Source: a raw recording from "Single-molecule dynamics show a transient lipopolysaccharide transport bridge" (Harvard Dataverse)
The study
The authors label one subunit of the machine at a time (LptA, B, C, D or E) and film it in bacteria, inferred to be live Escherichia coli. These proteins carry LPS from the inner to the outer membrane. Fast recordings are for tracking; slower ones, like this, are for spot lifetimes.

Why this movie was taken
It is one of several lifetime recordings of LptB, the cytoplasmic ATPase of the inner-membrane complex, in untreated cells; other recordings cover other subunits or treatments. Single-molecule TIRF lights only the side of each cell next to the coverslip. Grey is labelled LptB (tag and dye unknown); cell outlines are not shown. No stimulus is recorded. Frames are 0.50 s apart, 0 to 74.8 s, the first 150 of 400. A spot-rich 30.7 µm square, enlarged to 0.080 µm per pixel, was lightly smoothed and a static background subtracted; contrast is fixed and the brightest objects saturate. No bleach or drift correction. Spots can also vanish by bleaching, blinking or leaving the lit zone; some may be dye on the glass.

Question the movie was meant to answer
How long do individual LptB spots stay visible in one place, and do they move?

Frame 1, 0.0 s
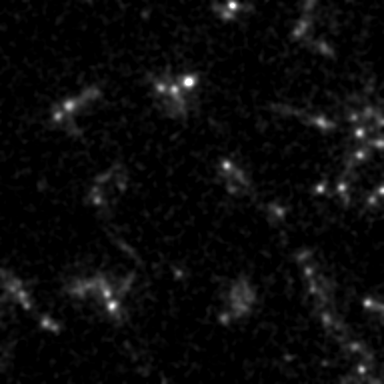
LptB is the cytoplasmic ATPase that powers LPS export in Gram-negative bacteria, here inferred to be E. coli. From other work, an LptB dimer sits beneath LptF and LptG in the inner membrane; ATP binding and hydrolysis drive LPS extraction from that membrane, and LptC and LptA pass it across the periplasm to LptD-LptE in the outer membrane. An LptB dimer in a complete bridge should be nearly immobile, tethered to the slow outer membrane, while one in an unbridged inner-membrane complex should diffuse and free cytoplasmic LptB should move faster still. Spot lifetimes therefore probe how long LptB stays held, though bleaching can shorten them.

At the start, labelled LptB appears in two forms: compact spots, and fainter haze in elongated patches that probably mark the lit side of rod-shaped cells. The spots are probably LptB that stayed local during the exposure; the haze is probably mobile or out-of-focus LptB, plus some autofluorescence. Some patches carry several spots, while one broad patch is mostly haze, so the visible mix varies between cells. Spot brightness also varies: one saturates beside two dimmer neighbours, perhaps holding several labels or being dye on the glass. A single frame cannot yet show which spots are held.

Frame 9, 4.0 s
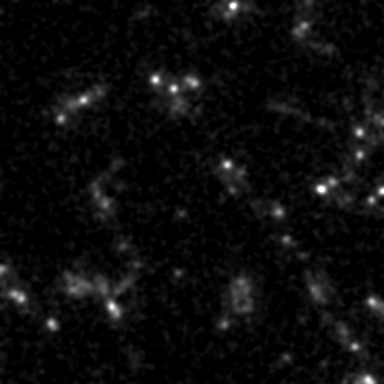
LptB is behaving as at least two populations: some molecules stay put while others move or turn over within seconds. The middle spot of a three-spot group, the spot at the end of a hazy cell and a pair about 1.8 µm apart in the crowded group hold position through the 4 s, as expected if LptB is tethered in a bridge to the outer membrane. Other slow complexes or dye on the glass could look the same. The three-spot group is probably several adjoining rods rather than one cell, so its spots need not share a pool.

Elsewhere two spots, one in a rod-shaped cell and one where it meets a fainter rod, are lost by 1.5 s, leaving a diffuse streak; a spot forms near the cell's opposite end at 2.5 s, and by 4.0 s one stands mid-cell and another at the junction. These could be mobile LptB slowing or newly captured, or labels recovering from blinking; half-second sampling cannot link them.

The saturating spot dims in stages over about 2 s, more consistent with several labels bleaching or leaving than with one label. Haze persists in most cells, so a mobile pool probably remains available to exchange with held LptB.

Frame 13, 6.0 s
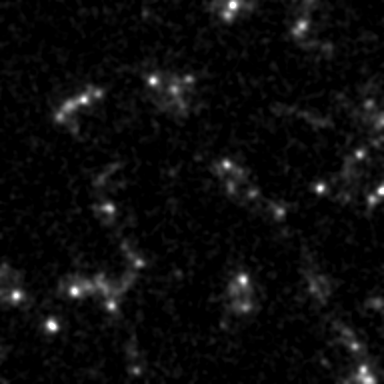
LptB is being held at new sites in places that showed mostly diffuse signal. In a branched hazy patch, probably several touching cells, a faint concentration at 4.5 s becomes a compact spot by 5.0 s and stays in place through 6.0 s. In another hazy patch, a spot forms near one end at 4.5 s and also holds, with a faint second at the opposite end by 6.0 s. Appearance within haze fits mobile LptB slowing as it joins a complex, probably one bound to a bridge, though recovery from a dark dye state would look alike.

Losses run alongside: one of two neighbouring spots in the crowded group vanishes by 5.0 s while its partner stays. Such abrupt loss could be release or bleaching. Near the field's edge, a close pair gives way to haze, then a single spot at 6.0 s, so regained signal need not be the same molecule. One bright spot lying outside any haze persists throughout and could be dye on the glass.

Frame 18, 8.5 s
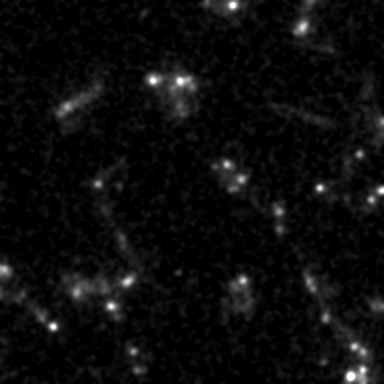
LptB switches from mobile to held in one curved, probably rod-shaped cell. Its signal is smeared along the cell at 6.5 s, as expected of LptB diffusing within one exposure, then a compact spot forms at one end by 7.0 s and stays almost in place to 8.5 s. Capture by a bridged complex would explain this, though slowing at the pole or dye recovery could too.

The reverse also occurs. A spot in the rod-shaped cell holds until 7.5 s, then only a streak remains at 8.0 s. Remaining haze is compatible with release but does not exclude bleaching. Another spot dims by 8.0 s and is gone at 8.5 s, as a streak becomes clearer beside it. That streak leads to a bright spot that had looked isolated, making dye on the glass less likely for that spot.

Lifetimes differ even within one hazy cell: the end spot first seen at 4.5 s persists, while its opposite partner has faded into haze by 8.0 s.

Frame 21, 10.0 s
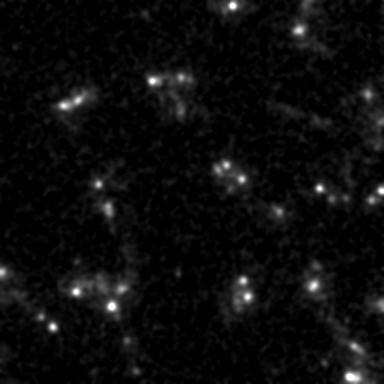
Held and mobile LptB keep interconverting, and some holds last about a second while others last much longer. In the rod-shaped cell that lost its spot by 8.0 s, LptB stays smeared along the cell through 9.5 s, then two compact spots stand out at 10.0 s. The cell therefore still had fluorescent LptB, which makes release and recapture plausible, although bleaching of one molecule and slowing of others would look the same.

In the curved cell, the spot that formed at 7.0 s does not stay tethered: between 8.5 and 9.0 s it gives way to one about 0.8 µm further along, which pauses there and dims by 10.0 s. Other inner-membrane proteins in E. coli diffuse at about 0.1 to 0.4 µm²/s (PMC4276291), enough for such a step in half a second, so an unbridged complex that paused fits better than a bridge, unless another LptB replaced it.

In the cluster beside the rod-shaped cell, a bright spot appears at 9.0 s and is gone by 10.0 s while the spot at the cluster's edge stays. Among the broad hazy cells, the end spot has held for about 5 s, as tethering would predict, and a second forms about 1.3 µm from it at 10.0 s.

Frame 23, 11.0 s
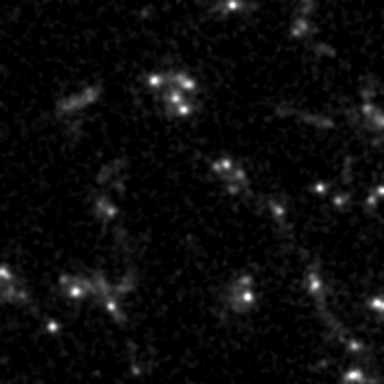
LptB slips back into motion in one cell while it settles in another. In the rod-shaped cell, the two spots of 10.0 s break into three weaker concentrations at 10.5 s and a diffuse streak by 11.0 s. That supports brief pauses or short-lived contacts over stable capture. LptB still fluoresces along the cell, so bleaching alone need not explain the loss, although some labels may also have bleached.

The neighbouring cluster of signal does the opposite. A hazy branch at 10.0 s concentrates at 10.5 s and resolves into two bright spots by 11.0 s, while the bright spot at the cluster's edge stays in place. Mobile LptB probably slowed there, perhaps joining bridged complexes, but dye recovery or entry into the lit zone could contribute, and the new spots have yet to show they last.

Elsewhere, a spot gives way to faint haze by 10.5 s while its neighbour remains, so local holds end independently.

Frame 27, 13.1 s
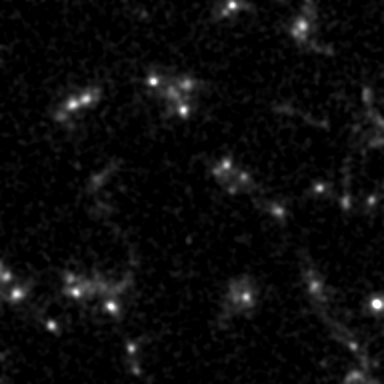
LptB settles again in the rod-shaped cell where it had been spread out. Its streak concentrates toward one end at 11.5 s and becomes a bright compact spot by 12.0 s, which stays almost in place through 13.1 s, when a second spot sharpens beside it. This longer pause fits mobile LptB being captured, though about one second cannot distinguish a bridge from a transient contact, and dye recovery remains possible.

In the neighbouring cluster, two adjacent LptB spots seen at 11.0 s have different fates: one weakens at 12.0 s and is lost by 12.6 s, while its partner and the spot at the cluster's edge hold. A third site turns diffuse at 12.0 s, compact at 12.6 s and dimmer at 13.1 s, suggesting exchange or blinking.

Among the broad hazy cells, which appear to be rods lying side by side, a bright spot weakens into haze by 11.5 s, and a dimmer one stands out near the same place at 13.1 s. Apparent lifetimes may therefore be cut short by dark periods as well as by release.

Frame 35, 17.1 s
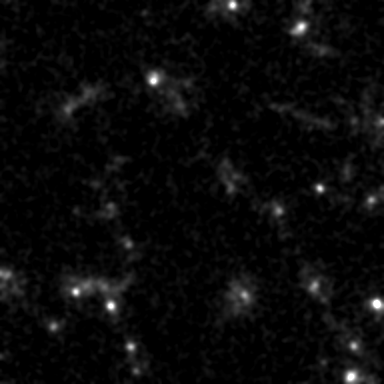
LptB is released, or its labels go dark, at several sites, while other sites keep holding it. In the rod-shaped cell, the older of the two spots is lost by 14.6 s, about 2.5 s after it formed, and the newer, over 1 µm away, lasts until 16.1 s before only a streak remains at 17.1 s. Stops of two or three seconds favour transient contacts over a durable bridge, though bleaching could also have ended them.

In the neighbouring cluster, a second spot sharpens at 13.6 s and both have dissolved into haze by 14.6 s. The edge spot stays put, as it has since 5.5 s, and becomes brighter and broader, so another labelled LptB probably settled nearby. In a hazy patch, an end spot held since the movie began is lost by 15.6 s as another brightens briefly along the side, perhaps one molecule relocating, but they cannot be linked. A hold of about 15 s is what a bridge would allow, and its quick end fits one release or one bleaching event.

New holding also begins: near the field's edge, haze gives way to a bright spot by 16.6 s that persists at 17.1 s. Two spots in the branched patch outlast the interval, so stable and short holds coexist.

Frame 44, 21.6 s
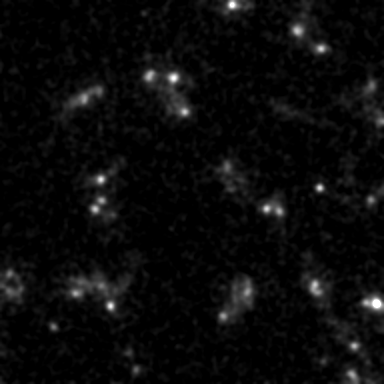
LptB is being held at several new sites in a dim group of hazy patches, which shows that dim cells still have LptB able to fluoresce. One compact spot there stands out by 18.1 s and keeps its place through 21.1 s, while others form close by from about 20 s. By 21.6 s the first is lost but its neighbours remain, so this hold of three to four seconds ends on its own, by release or bleaching.

The rod-shaped cell shows looser behaviour. Its LptB streak breaks into three concentrations at 18.1 s, gathers mainly into one at 18.6 s, then shifts between beads and streak, which fits brief contacts more than tethering. In the neighbouring cluster, LptB stays diffuse until about 21 s, then two spots sharpen at 21.6 s as the edge spot, in place for about 16 s, is lost and a weaker one stands about 0.5 µm away. Perhaps LptB moved between sites, or a label already beside it was left behind, but the molecules cannot be linked.

Two neighbouring spots remain together from 20.1 s in another cell, and one spot in the branched patch stays fixed throughout, as bridge-bound LptB should.

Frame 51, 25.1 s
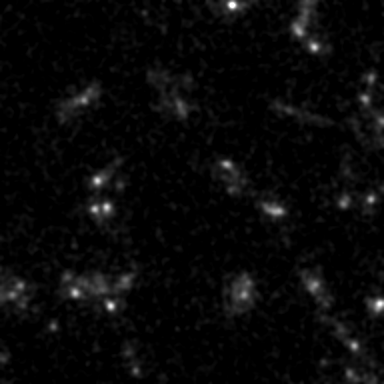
LptB loses several holds here while mobile LptB stays visible around them. In the cluster beside the rod-shaped cell, three spots stand out at 22.1 s. One is lost by 22.6 s; the spot at the cluster's edge stays put until 24.6 s; and the third shifts about 1 µm along its cell between 22.1 and 24.6 s, as a slowly diffusing, unbridged complex would. All have given way to haze at 25.1 s. A bright isolated spot, fixed and steady since the movie began, also drops out within one frame at 22.1 s, as one bleaching or release event would give; being isolated, it may have been dye on the glass.

Among the side-by-side hazy cells, an end spot is lost by 22.1 s in one rod. In another, a site already holding a dimmer spot since about 13 s brightens from 22.1 s and falls back by 24.6 s, so a second label probably joined it briefly; the two sites are in different cells, so relocation is unlikely. Below the rod-shaped cell, one spot holds throughout, while the pair beneath it changes partner by 23.1 s and then stays put.

The rod-shaped cell's LptB concentrates at one end at 23.1 s, then spreads again. A narrow neighbouring cell shows only a streak, probably mobile LptB without lasting capture.

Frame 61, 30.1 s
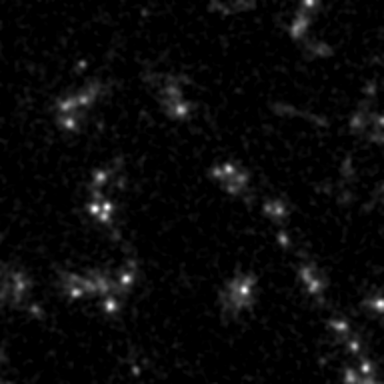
LptB visits new sites briefly while a few sites keep holding it, and two long holds end. One bright spot near the field's edge and a dimmer one in the crowded group, both in place since the movie began, go out almost together at about 26 s, each within a frame or two, as release or bleaching of single labels would give.

In the cluster beside the rod-shaped cell, a bright spot at one end at 26.1 s is followed at 26.6 s by one about 3.4 µm away, then at 27.1 s by a third about 1.1 µm from the first while the second is still lit. These are different molecules, probably in adjoining rods. The rod-shaped cell's LptB concentrates at one end, then at the other from 26.6 s, and disperses by 29.1 s.

The pair below stays fixed, as tethering predicts, and a third spot sharpens beside it by 29.6 s. The spot above that pair, in a separate rod, persists but smears and shifts about 0.7 µm while the pair does not, so it is probably loosely confined or replaced by another molecule, and a lasting spot need not mean a rigid bridge.

In the branched patch, a spot gained at 25.6 s holds to the end beside two older ones, while a spot in the crowded group turns diffuse after about 3 s.

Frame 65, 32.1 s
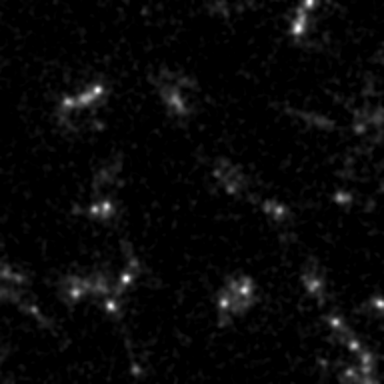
LptB lets go at several sites within about a second, while a few tethered-looking spots outlast the interval. In a pair of side-by-side hazy cells showing four spots, the two brighter ones fade together between 30.6 and 31.1 s, leaving haze with weak concentrations. Other cells keep bright spots, so a general loss of focus is unlikely; independent releases or bleaching that happen to coincide would fit.

The loosely confined spot above the fixed pair becomes a curved streak by 30.6 s and does not re-form. That supports a mobile or weakly held complex over a rigid bridge. The pair stays fixed, whereas its third member, held since 29.6 s, is largely lost by 32.1 s.

In the rod-shaped cell, LptB spreads out by 31.1 s, then concentrates at one end at 31.6 s and stays there at 32.1 s. The neighbouring cluster loses its end spot to a short streak at 32.1 s, compatible with renewed motion. Among the broad hazy cells, a spot appears by 31.6 s in one rod while the persistent spot holds in another, and all three spots in the branched patch hold.

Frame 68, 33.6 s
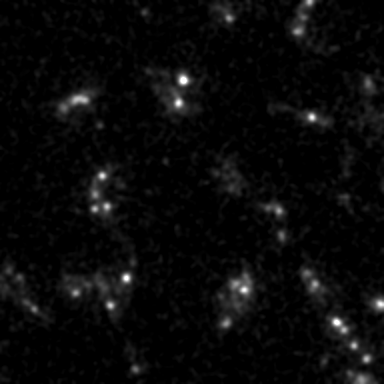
LptB settles in several cells where it had been mobile. In the neighbouring cluster, the streak left at 32.1 s tightens into a spot at 32.6 s. A second, saturating spot appears by 33.1 s about 1.6 µm away, probably in the adjoining rod, and stays put at 33.6 s. It is brighter than most single spots and arose within one frame from faint signal, so it may be several labels captured together or dye recovery.

Above the fixed pair, haze becomes a curved streak at 33.1 s and two spots at 33.6 s. LptB there was therefore not all lost at 30.6 s. The pair itself has now held for about ten seconds, as bridging would predict. A narrow cell's streak also yields a bright spot, less than 1 µm from where that cell was lit in the first second, but only at 33.6 s, so it may be a pause.

The rod-shaped cell does the reverse: its end concentration shifts inward and smears by 33.6 s. Among the broad hazy cells, the recent second spot is lost by 33.1 s while the older one holds in its own rod.

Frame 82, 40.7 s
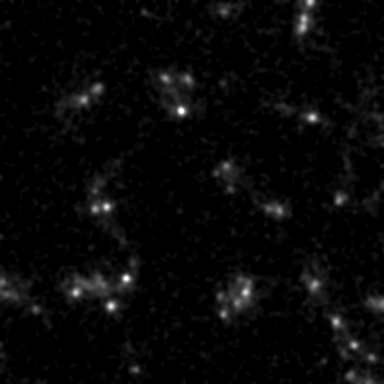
LptB now holds at a site in the narrow cell that looked as if it might be only a pause: the spot first seen at 33.6 s stays put through 40.7 s. About seven seconds in place, within a cell that otherwise showed a streak, favours capture by a slow complex, probably a bridge. The fixed pair has lasted about 17 s and all three spots in the branched patch remain, whereas the spot above the pair fades by 37.1 s and leaves only haze.

In the neighbouring cluster, the saturating spot is gone by 34.6 s as a bright one stands out about 2.6 µm away. Signal then alternates between the two ends, so at least two labels are involved, perhaps blinking, exchanging or in adjoining rods; two dim spots remain there at 40.7 s. A third site gains LptB by 35.1 s and keeps it, while a spot beside it, held for about four seconds, is lost by 40.2 s.

The rod-shaped cell's LptB keeps shifting between ends, streak and spots, consistent with transient contacts.

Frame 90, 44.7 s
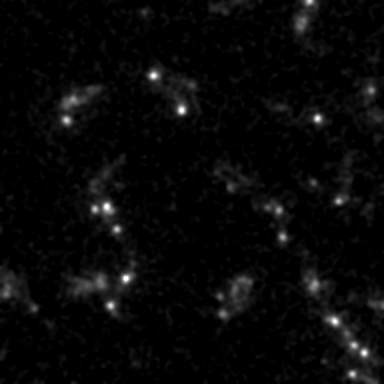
LptB is captured at new sites while older holds outlast the interval, but one long hold ends and another reads differently now. In the branched patch, a spot fixed since 5.0 s is lost at 42.2 s, after about 37 s; it was still clearly lit at 41.7 s, so one label bleaching or one complex letting go would explain it.

In the narrow cell, the spot dims at 41.2 s, then sits about 0.4 µm along from 41.7 s, slightly brighter, and stays there. This weakens the earlier case for a single rigid bridge: a confined complex may have shifted, or another LptB replaced the first.

In the cluster beside the rod-shaped cell, LptB forms a bright spot at 41.2 s about 1 µm from a site lit at 40.7 s. It then keeps its place through 44.7 s, so mobile LptB probably settled there, while the spot opposite holds throughout. The fixed pair has now lasted about 21 s, and another spot sharpens beyond it, in the next rod, from 43.7 to 44.7 s.

The rod-shaped cell's LptB spreads into a streak; the spot near its end at 44.7 s lies in a fainter adjoining rod. The broad hazy cells lose their central concentrations by 42.2 s and keep their haze, compatible with release or bleaching.

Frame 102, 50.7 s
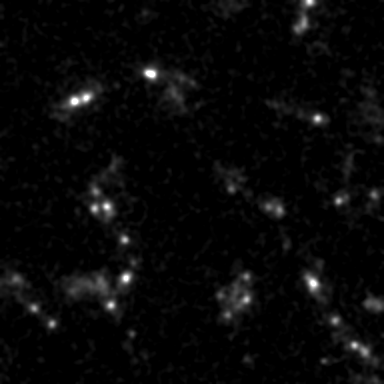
LptB changes from brief stops to a sustained hold in the rod-shaped cell. It is still a streak at 45.7 s, then a compact spot forms inside the cell at 46.2 s and keeps its place through 50.7 s, with a second about 0.9 µm away from 50.2 s. More than four seconds is long for this cell and fits capture by a slow complex, though a bridge is not proven.

In the neighbouring cluster, LptB lights a double spot by 46.7 s that soon dims. A bright spot held since about 35 s keeps full brightness to 48.2 s and is gone at 48.7 s, so a hold of about 13 s ends within one frame, as release or bleaching of a single label would. The spot at the cluster's other end brightens and elongates, so another label probably joined it.

The fixed pair has lasted about 27 s, whereas the spot beyond it dims, returns and, after 48.7 s, slides about 0.7 µm along its own rod. Because the pair stays still, this suggests a slowly diffusing, unbridged complex or replacement by another LptB, rather than tethering.

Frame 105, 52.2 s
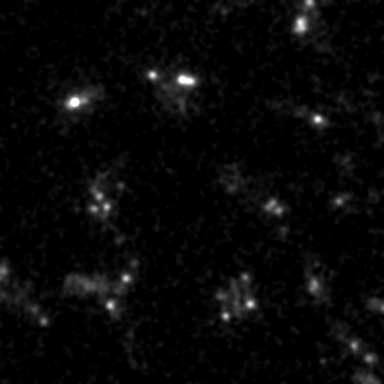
LptB gains and loses partners at sites that otherwise stay occupied. In the rod-shaped cell, one of the two spots seen at 50.7 s shrinks to a faint tail by 51.2 s, while the other stays in place and brightens by roughly a third, saturating through 52.2 s. The second stop was therefore brief. The brightening suggests that another labelled LptB joined the held one, although dye fluctuation could also explain it.

In the neighbouring cluster, the elongated spot becomes compact by 51.7 s and smaller by 52.2 s, as expected if one of several labels left or bleached. About 2.5 µm away, probably in an adjoining rod, faint concentrations at 51.2 s give way to one bright spot, then a saturating double spot at 52.2 s. Mobile LptB probably settled there, but nothing shows that it came from the dimming site.

The fixed pair has now lasted about 29 s, and the narrow cell's spot about 10 s. The shifting spot beyond the pair fades out by 51.7 s, in keeping with a weaker hold or bleaching. Among the broad hazy cells, another spot has settled at one end from 51.7 s.

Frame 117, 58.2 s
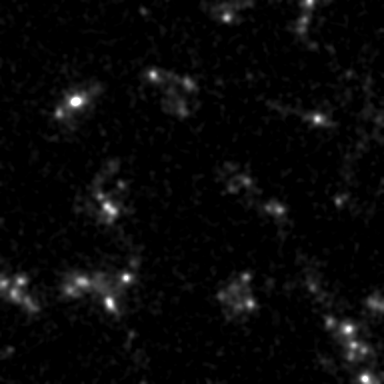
LptB in the rod-shaped cell is now in its longest hold: the spot first seen at 46.2 s has kept its place for 12 s while haze remains around it. Tethering in a bridge would explain this. A second site lights up at 58.2 s at the junction with a fainter adjoining rod, so it may not belong to this cell.

In the neighbouring cluster, the double spot loses one member to a curved tail by 53.2 s and is only haze by 54.7 s, so that stop was brief. A steadier spot opposite is dark at 54.7 and 55.2 s but back in the same place from 55.7 s, which favours blinking over release and recapture.

The fixed pair behaves similarly: one member drops out at 54.2 s, returns by 55.2 s and is gone again from 56.7 s. Its partner has held for about 35 s, gaining a new neighbour. The narrow cell's spot reaches 16 s, and one at an end of the broad hazy cells has held for over 6 s.

In the branched patch, a spot fixed since the movie began becomes brighter and elongated at 57.2 s and stays so. A second labelled LptB probably settled within a few tenths of a micrometre of the first, rather than replacing it.

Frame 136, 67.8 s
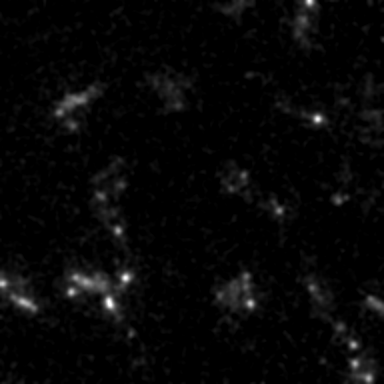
LptB reaches the end of two of its longest visible holds. In the rod-shaped cell, the spot held since 46.2 s fluctuates, dims by 66.3 s and is gone at 67.8 s, leaving a streak. About 21 s in place is what a bridged complex would give, and dimming before loss suggests several labels leaving or bleaching in turn; the streak shows that mobile LptB remains but not that it came from the spot. The site at the junction with the fainter adjoining rod is intermittent, so contacts there were brief or its labels blinked.

The fixed pair's bright survivor lasts until about 65 s, over 40 s, and is lost with its neighbour by 66.3 s. About 2 µm farther along, in the next rod, a spot flashes at 63.8 s, is missing at 65.8 and 66.3 s and is back in the same place from 66.8 s. It was lit before the pair vanished, so it is unlikely to be their relocated LptB. The site also lies where a spot stood near 44.7 s, so LptB may return to it.

A central hazy cell holds a bright spot for only about 2.5 s, lost by 66.3 s. The narrow cell's spot remains sharp after about 26 s, and the branched patch keeps its spots, arguing against focus loss.

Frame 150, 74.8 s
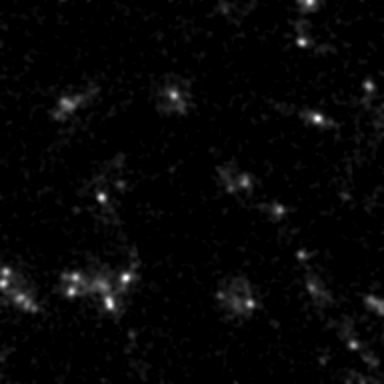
LptB is still dividing between brief stops and long holds as the movie ends. In the cluster beside the rod-shaped cell, a spot stands out in one rod at 68.8 s. From 69.8 s another forms in the adjoining rod and keeps its place through 74.8 s, about 5 s, so mobile LptB was probably captured there; lying in a different rod, it is unlikely to be the earlier molecule. A second spot, present at 72.3 s, is gone by 73.3 s.

In the rod-shaped cell, LptB shifts along the streak and gathers at one end at 71.8 s before spreading again, as unbridged complexes making transient contacts would. The spot at 73.3 to 74.3 s sits at its junction with a fainter rod. Elsewhere two bright neighbours vanish by 71.3 s while an adjacent spot stays. One bright spot outside any haze lasts only around 72.3 s and may be loose dye.

The narrow cell's spot has been in its present place for about 33 s, and a spot in the branched patch has been fixed since 25.6 s, about 49 s, both still bright. Visible holds thus range from about a second to at least tens of seconds; spots still lit give only minimum lifetimes, and bleaching may have shortened others.

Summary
LptB is the ATPase that powers LPS export. From other work, it drives LptF-LptG to pull LPS from the inner membrane (PMC6744409) into an LptC-LptA-LptD bridge. An inner-membrane protein slows when it is coupled to the outer membrane (shown for TolA, PMC5852019), so LptB in a complete bridge should be nearly immobile, while LptB in unbridged complexes should diffuse.

The movie shows behaviours that fit both states coexisting throughout. One rod-shaped cell alternated between streaks and short stops before holding one spot from 46.2 until about 67 s. Below it, a fixed pair stood out from about 23 s, and one member lasted until about 65 s. A narrow cell was lit briefly at the start, then showed a streak until 33.6 s; its spot shifted about 0.4 µm at 41.7 s, then stayed to the end. In a branched patch of touching cells, spots held for 37 s, for at least 49 s and for the whole movie. Short visits of about a second continued elsewhere. Haze persisted to 74.8 s, so fluorescent LptB remained available, some of it probably mobile. Mobile LptB probably exchanges with held LptB, but individual molecules could not be followed through that exchange.

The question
Partly answered. LptB spots stay visible in one place for anything from about one second to at least 49 s, and one site was lit in every frame for 75 s. About three-quarters of bright-spot appearances lasted 1.5 s or less, and about 6% lasted over 10 s, though flicker breaks some long stays into short ones. Most long-lived spots barely move. Some spots do: shifts of 0.7 to 1 µm along a cell were seen near 9, 22 to 25, 27 and 49 s, and streaks suggest motion too fast to resolve at 0.5 s. Other inner-membrane proteins diffuse at about 0.1 to 0.4 µm²/s (PMC4276291), which would smear an unbridged complex over 0.5 µm or more in one frame interval. The movie cannot give true binding times. Signal over the cells fell by only about a fifth, which makes bleaching a poor explanation for most second-long stops, but held labels are lit continuously and several long holds ended within a frame or two, as bleaching or release would. Blinking, replacement, dye on the glass and the recording's end also distort lifetimes, and nothing proves that held spots are bridges.

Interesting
1. Some sites stay occupied. The lower spot of the branched patch is present in every frame and at nearly the same place, and gains what is probably a second label at 57.2 s. A site beyond the fixed pair was lit near 44.7 s and again from 63.8 s. LptB may return to lasting sites, several labels may share one, or a label may be stuck to the glass. Position is certain, molecular identity is not. Bleaching one site and watching for recovery would test this.

2. LptB may have an intermediate, loosely confined state. Spots in cells next to the fixed pair shifted 0.7 to 1 µm while the pair stayed still, so stage drift is excluded. Replacement by another molecule is possible, so confidence is low to moderate. Faster tracking, with LptD co-imaged or LptA depleted, could separate unbridged complexes from bridges.

3. Some spots brighten in place, by about a third or more, as in the rod-shaped cell at 51.2 to 52.2 s and the branched patch at 57.2 s, perhaps because several complexes gather there. One LptB dimer can itself carry two labels, so confidence is low. Counting bleaching steps in fixed cells, calibrated with a known dimer, would help.

